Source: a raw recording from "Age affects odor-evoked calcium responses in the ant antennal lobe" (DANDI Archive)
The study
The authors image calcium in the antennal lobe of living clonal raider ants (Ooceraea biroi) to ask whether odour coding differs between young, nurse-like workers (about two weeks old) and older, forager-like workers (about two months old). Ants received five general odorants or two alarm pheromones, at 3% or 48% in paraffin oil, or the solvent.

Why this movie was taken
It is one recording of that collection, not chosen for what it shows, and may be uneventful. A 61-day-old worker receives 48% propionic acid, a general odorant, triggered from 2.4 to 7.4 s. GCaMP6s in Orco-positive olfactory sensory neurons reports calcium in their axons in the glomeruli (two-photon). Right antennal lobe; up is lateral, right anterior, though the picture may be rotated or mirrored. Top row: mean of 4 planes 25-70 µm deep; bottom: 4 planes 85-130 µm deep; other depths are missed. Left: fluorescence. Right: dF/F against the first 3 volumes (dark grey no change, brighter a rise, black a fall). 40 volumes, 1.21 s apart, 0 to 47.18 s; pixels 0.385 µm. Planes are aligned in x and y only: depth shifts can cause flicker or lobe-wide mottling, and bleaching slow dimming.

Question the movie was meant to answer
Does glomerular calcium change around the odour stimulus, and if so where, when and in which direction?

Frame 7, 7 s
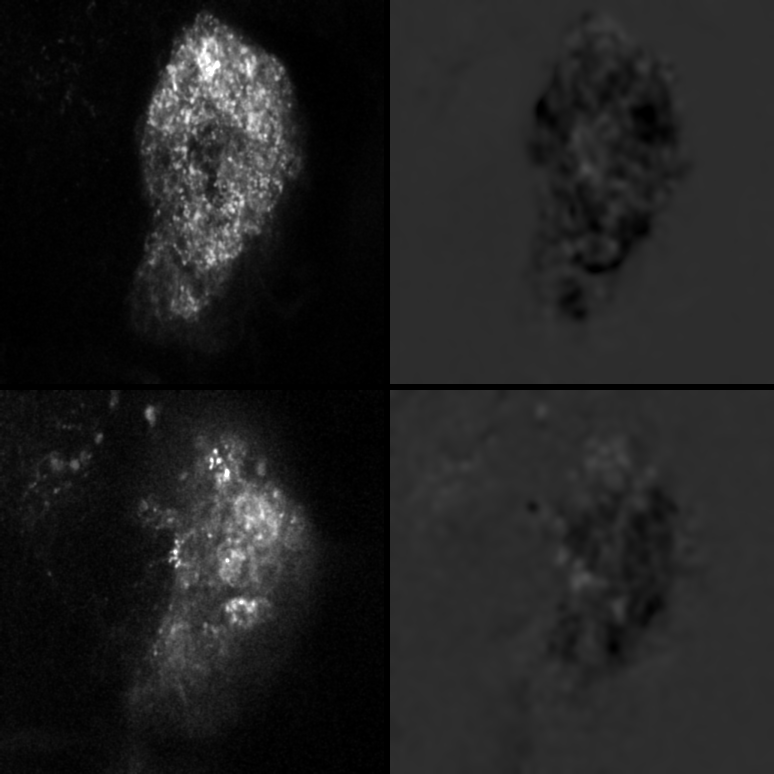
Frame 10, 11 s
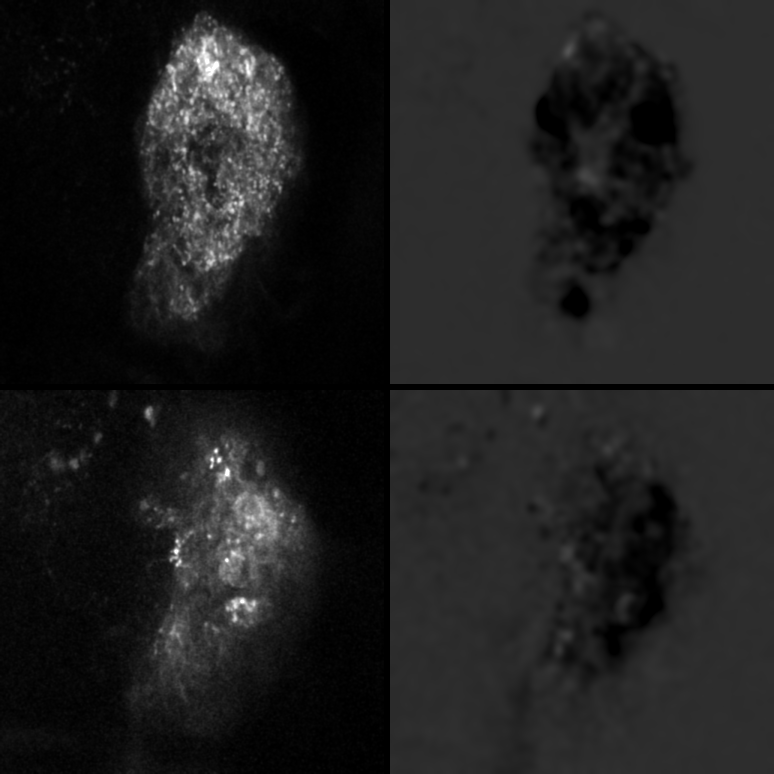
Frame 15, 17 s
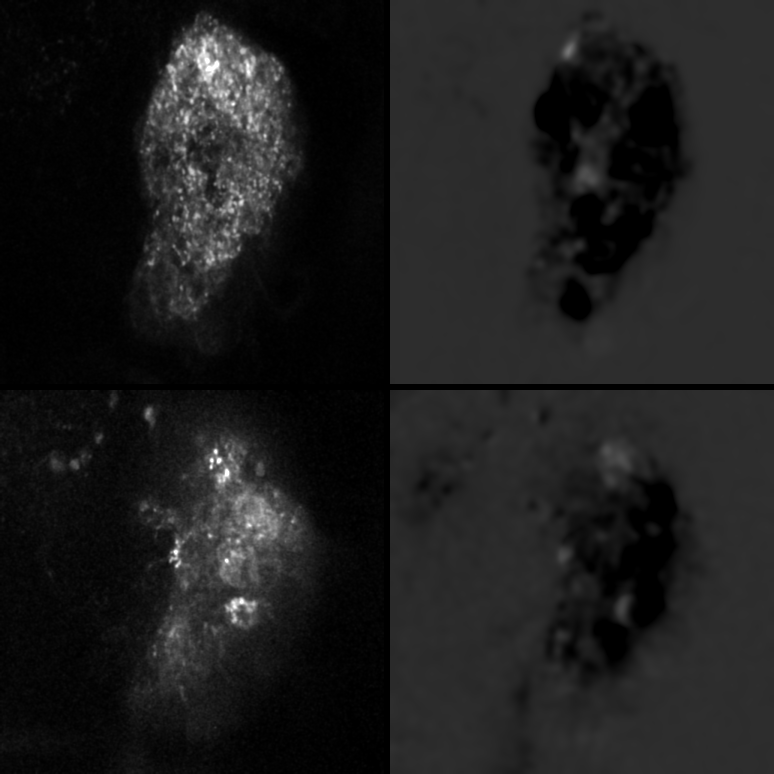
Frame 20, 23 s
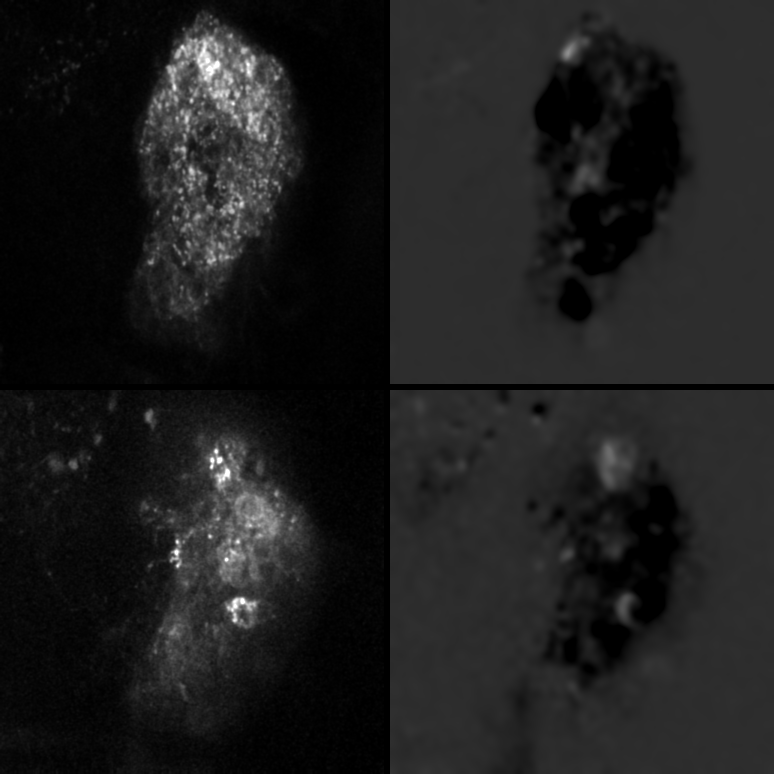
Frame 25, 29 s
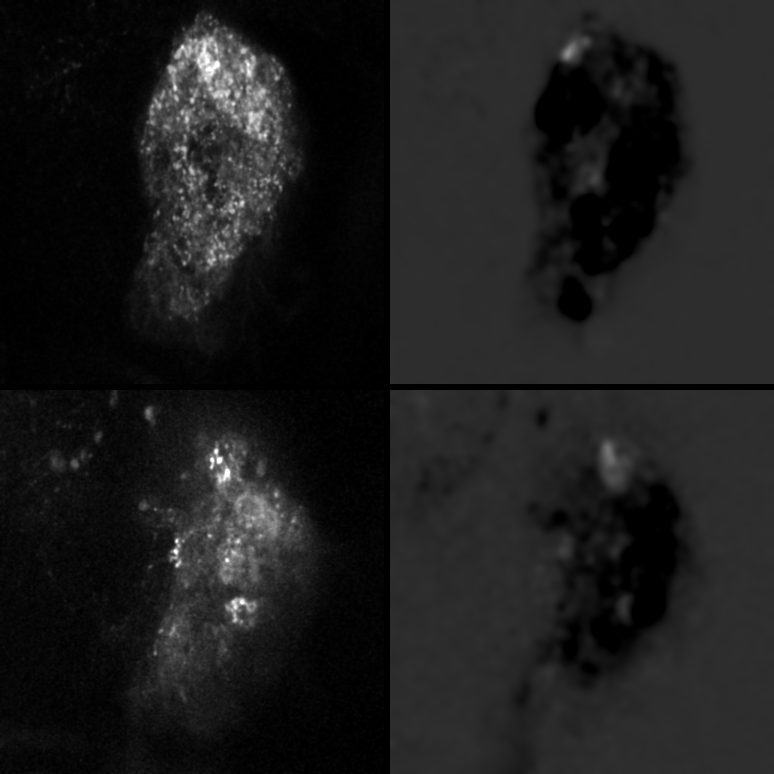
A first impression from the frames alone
Anterior terminals lose almost half their calcium signal around the odour, then partly recover in place. Seen: this patch separates from the general dimming, darkens fastest at about 6 to 8 s, is lowest near 17 to 19 s, and by 29 s returns from just over half to about three quarters of baseline, with the same bright terminals reappearing. Nearby terminals do not follow. Known: some fly odours silence tonically active receptors, and presynaptic inhibition limits calcium in sensory terminals. Inference: propionic acid probably suppresses tonic activity in particular glomeruli, or activates unreported neurons, perhaps Ir8a-type, that inhibit these terminals laterally. According to the earlier notes, a second propionic acid trial repeats the fall with full recovery, and 3-hexanone gives only a slow decline. Against this, the patch had already dropped about 10% at 2 s and depth is uncorrected. Cytosolic acidification by a permeant acid, which dims GFP-based sensors, is another possible cause.

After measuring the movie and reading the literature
An acid odour dims one ant smell-centre patch
In one old ant, a small patch of smell-nerve endings lost about 40% of its calcium-sensor light for some 20 seconds and then recovered in place, in two of two propionic acid trials but not in the one 3-hexanone trial, which fits an odour that quiets nerve cells already active at rest, although depth movement is not excluded.

Tests first. Depth registration, solvent and 3% trials, a calcium-independent marker and GABA block could not be run, and none of the 2 other ants that could be tested shows the same patch dipping and recovering. The claim is therefore about one ant.

Orco-positive sensory axons fill the ant's glomeruli, and many insect olfactory neurons fire at rest (established), so an odour can lower as well as raise terminal calcium. In this old worker a 5.4 um disc at the anterior margin falls from 1.04 to 0.57 of baseline by about 17 s and is back at 0.75 by 29 s. The whole lobe fades to about three quarters, so the local part is smaller: against its ring the patch falls to 0.72 and returns to about 1. Its texture stays registered to about 1 px while its gain falls and returns, as if the same terminals dimmed in place.

The best evidence is the repeat. A blind count of dipping and recovering discs gives 5 of 159 in this movie, 4 of them on the patch; 4 of 154 in the ant's second propionic acid trial, all on the patch; and 0 of 154 with 3-hexanone. The discs overlap and the thresholds were set afterwards. The repeat starts from a nearly flat baseline, which answers the worry about an early drop. A second patch on the opposite margin also dips, but recovers convincingly in only one trial.

Much speaks against a simple reading. Whole-lobe dip maps are as similar between this movie and 3-hexanone (0.36) as between the two acid trials (0.34), and 3-hexanone has an equally deep dip elsewhere. The trough comes 8-12 s after the valve closes. In the repeat, the patch overshoots to 1.2 and its ring brightens as it dims. Each panel averages four planes without depth alignment, so a repeatable depth movement after the acid could produce a patch like this. The returning texture and the lack of a matching rise in the deeper panel argue against that but do not exclude it.

I infer suppression of resting calcium; the cause is untested. Direct receptor inhibition, lateral inhibition and acidification cannot be told apart. The source paper already reports a very small propionic acid decrease in two glomeruli of young ants, and its peak maps keep increases. Odour inhibition seen with GCaMP in fly sensory terminals and slow decreases in ant projection neurons are published. What is left is a larger, reproducible case in one animal.

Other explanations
1. Depth shift of the lobe after the odour (about 25%). For: planes are aligned only in x and y and averaged over four depths, so a small z movement can dim a thin glomerulus; in the repeat, bright structure appears just beneath the patch as it dims; texture correlation falls to 0.73-0.82 in the trough in both trials; an acid could evoke the same movement each time. Against: the same terminals scale down and return; rest-of-lobe texture in the main movie shows no trough and recovery of the same timing (0.92, 0.86 at frame 16, then 0.75-0.86); the deep panel beneath does not rise as the patch dims (0.71 main, 0.73 repeat near frame 18); 0 of 154 discs with 3-hexanone. Movement toward the undisplayed planes is not excluded.

2. Cytosolic acidification dimming the sensor (about 10%). For: slow time course, outlasting the odour; 48% acid. Against: restricted to a patch or two, far from the antenna. Untested; a search found no direct report in olfactory neurons.

3. Bleaching (under 3% for the patch; likely for much of the lobe-wide decline, which also occurs with 3-hexanone). Bleaching would not recover.

4. Lateral inhibition from activated glomeruli: a subset of the main explanation. A deep lateral region rises to 1.16-1.19 in the main movie, but not in the repeat (1.01 then 0.75-0.93 until frame 18) and does with 3-hexanone, so it is not a supported driver.

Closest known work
Nearest: PMC11265976 (opened): same dataset, odour and sensor; a very small propionic-acid decrease in two glomeruli of young ants. Left as new: size (about 40% raw, about 25% beyond surroundings), an old ant, slow recovery, perhaps another glomerulus; in one ant only.

PMC5676773, Cao 2017 (opened passages): inhibitory odours close basally active Drosophila receptors; inhibition confirmed by GCaMP6m in glomeruli. Same kind of event in terminals; fly, other odours (e.g. linalool, Or56a), with proof of mechanism that is missing here.

PMC2841603 (opened passages): Camponotus fellah ant antennal lobe, 12% of responses are calcium decreases, slower than excitations. Same direction and lobe; but projection neurons, a dye, aliphatic alcohols, aldehydes and ketones, minima by about 1 s after odour offset.

PMC6957311 (opened passages): acetic acid raises chloride without a significant calcium response in Drosophila Orco-line sensory neurons on the antenna. Same acid class; fly, chloride sensor.

PMC6660600 (opened passages): mosquito receptors inhibited by eucalyptol and fenchone; not acids.

PMC6451019 (search abstract only): ephaptic inhibition between fly receptor neurons.

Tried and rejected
- xy drift: best local shift 0-1 px in the main movie.
- Saturation: about 0.05% of top-row pixels.
- Bleaching as cause of the patch: rejected by recovery.
- Posterior patch as part of the response: rejected, it also declines with 3-hexanone and does not recover.
- Opposite-margin patch as a fully repeated unit: weakened, it passes the count in 1 of 2 acid trials.
- Dip depth alone, and whole-lobe map correlation, as evidence: rejected.
- Deep lateral rise as driver: rejected, not acid specific.
- Homology across ants after rough alignment (r 0.95 and 0.94): near this site the 60-day ant reaches only 0.85 and the young ant 0.88; the young ant's spot then rises to 1.34, which resembles the overshoot but could be drift.
- rec_16046407 swings between 0.77 and 1.38 of baseline across the lobe and was excluded.
- Ir8a, acidification, spontaneous activity: searches gave no direct test; the ant spontaneous-activity preprint gave no match.

